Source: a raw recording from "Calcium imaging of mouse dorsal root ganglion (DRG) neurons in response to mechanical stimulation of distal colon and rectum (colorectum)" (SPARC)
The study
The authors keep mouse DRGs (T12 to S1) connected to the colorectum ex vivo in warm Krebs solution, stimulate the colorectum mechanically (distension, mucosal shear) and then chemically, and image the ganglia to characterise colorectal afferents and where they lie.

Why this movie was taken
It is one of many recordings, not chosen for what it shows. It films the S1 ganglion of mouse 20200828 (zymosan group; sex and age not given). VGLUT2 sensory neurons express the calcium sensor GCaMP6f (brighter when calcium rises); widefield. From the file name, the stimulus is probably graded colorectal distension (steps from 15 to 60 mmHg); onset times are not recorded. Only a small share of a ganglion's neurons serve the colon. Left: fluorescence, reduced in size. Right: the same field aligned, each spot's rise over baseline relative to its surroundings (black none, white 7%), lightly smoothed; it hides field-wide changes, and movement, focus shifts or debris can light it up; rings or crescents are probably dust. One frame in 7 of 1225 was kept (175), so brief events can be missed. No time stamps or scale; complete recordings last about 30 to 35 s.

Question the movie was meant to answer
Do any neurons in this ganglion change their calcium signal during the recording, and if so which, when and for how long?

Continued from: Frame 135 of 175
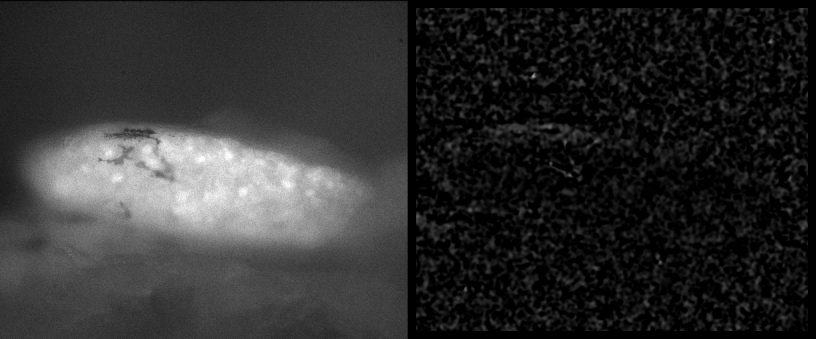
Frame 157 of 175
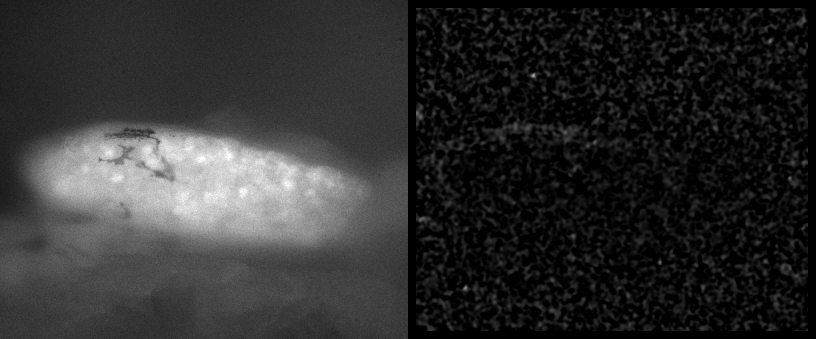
The active S1 neuron stays silent, now in its longest pause of the recording: no spot stands out at its site in any sampled frame from 136 to 157. Counted from frame 130, calcium has shown no detectable rise for about 5 s if the recording is full length, against gaps of about 1 s or less between its earlier bouts. Only a response lost between sampled frames could have been missed, and most of its earlier transients lasted several frames. The ending has probably lost its stimulus, although adaptation or a quieter spontaneous phase remains possible.

The ganglion makes no new outward step during this silence. Earlier it stepped out four times, at about frames 8, 41, 73 and 106, for about 24 frames each, and the neuron fired in all four periods. A regular series that stops together with the firing is what four held distension steps would produce; published work on this preparation used four 5 s steps of 15, 30, 45 and 60 mmHg [PMC6513768].

The lines along the pigmented cells fade as focus recovers, yet the band along the upper margin persists to 157, so the ganglion has probably settled at a slightly different position. The second neuron also stays quiet.

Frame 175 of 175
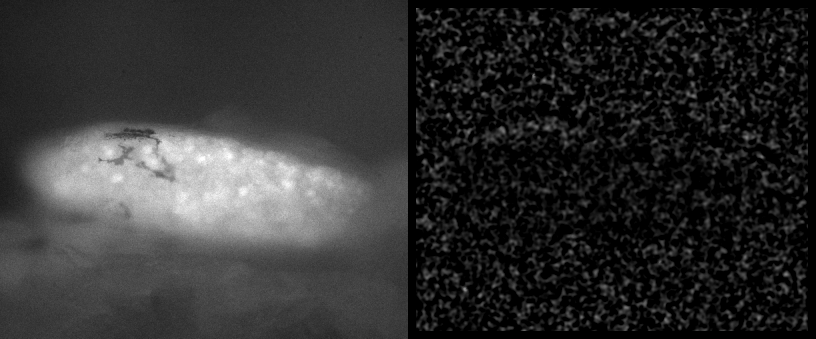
The second S1 neuron, nearer the tip, fires again, while the first active neuron stays silent. The second cell's spot appears at frame 162, climbs slowly to 166, then rises faster to a peak at 169 and fades by 174. It is the soma that signalled weakly at about frames 98 to 106, about four soma widths from the first, and this rise is nearly twice as strong. The whole event lasts about 2 to 2.5 s if the recording is full length. A slow climb followed by a steeper one fits a few spikes and then a faster burst adding calcium before the soma can clear it; the smooth fade fits firing that has stopped. At 175 the spot is gone, but the noise is higher there.

The ganglion makes no outward step while the spot grows, so neither movement nor a held distension is an obvious cause. Spontaneous firing, perhaps promoted by zymosan, or a late response as the gut recovers, would both fit.

Across the recording, two visible neurons behave differently. The first fires during all four displaced periods, sometimes outlasting them, and is silent for the last 7 to 9 s, as a distension-driven afferent would be. The second fires twice, mostly outside those periods.

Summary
DRG somata receive spikes from their peripheral endings. Spikes open calcium channels, GCaMP6f brightens, then pumps and buffers clear the calcium. In this S1 ganglion two small neurons in the tapering half signalled, about four soma widths apart; other visible somata showed no convincing response. Times assume about 0.2 s per sampled frame. The first neuron, beside a brighter soma, gave transients at frames 9 to 15 (2 to 3 s) and 25 to 34 (5 to 7 s), then a prolonged rise at 42 to 73 (8 to 15 s), probably held up by repeated spikes. Brief transients followed at 78 to 80, possibly 84 to 86, and at 90 to 104 (18 to 21 s), then a second prolonged rise at 107 to 129 (21 to 26 s), then silence. The second neuron, nearer the tip, rose weakly at 98 to 106 (20 to 21 s) and more strongly at 162 to 174 (32 to 35 s). The ganglion stepped out of position four times, at about frames 8 to 32, 41 to 65, 73 to 97 and 106 to 129, without lighting up similar somata.

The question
Answered for visible, in-focus cells: two neurons change their calcium signal. The first has two long rises of about 6 and 4.5 s and several transients of about 0.5 to 2 s; frame 57 shows its peak, frames 41 and 77 the same site quiet. The second has two rises of about 1.5 to 2 s and 2.5 s; frame 169 shows its peak. The first neuron is probably distension-driven. The four displacements resemble the published protocol of four 5 s steps from 15 to 60 mmHg [PMC6513768], recur at the same frames in other distension recordings of this series, and the neuron fires in each, here and in another recording of this ganglion. The steps are inferred from tissue movement, not from a pressure record. The second neuron mostly fires outside them, so spontaneous firing is likelier. Brief or out-of-focus responses could have been missed.

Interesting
1. The first neuron fires in all four displaced periods, including the first, and is silent after the last. A low-threshold muscular afferent would behave so; such cells are about a third of colorectal afferents in S1 [PMC6513768]. Confidence is moderate. Record pressure with imaging and add mucosal shear, which muscular afferents should ignore.

2. Its answer does not grow steadily: the second period gives the strongest rise, the third only brief transients, the fourth a strong rise again. Incomplete recovery after the long discharge might explain the weak third, but the strong fourth would then need greater pressure. Nerve traction by the moving tissue is a rival cause. Confidence is low. Repeat the steps in random order, and pull the nerve gently without distension.

3. The second neuron fires mainly when the ganglion is not displaced, and the two cells overlap only at about frames 98 to 105, out of step. Colonic inflammation in mice increases gap-junction coupling between satellite glia and makes colon neurons more excitable [PMC4602093]; no spread to the bright neighbouring soma is visible here. Confidence is moderate. Compare firing without distension in zymosan and saline ganglia, with and without a gap-junction blocker.

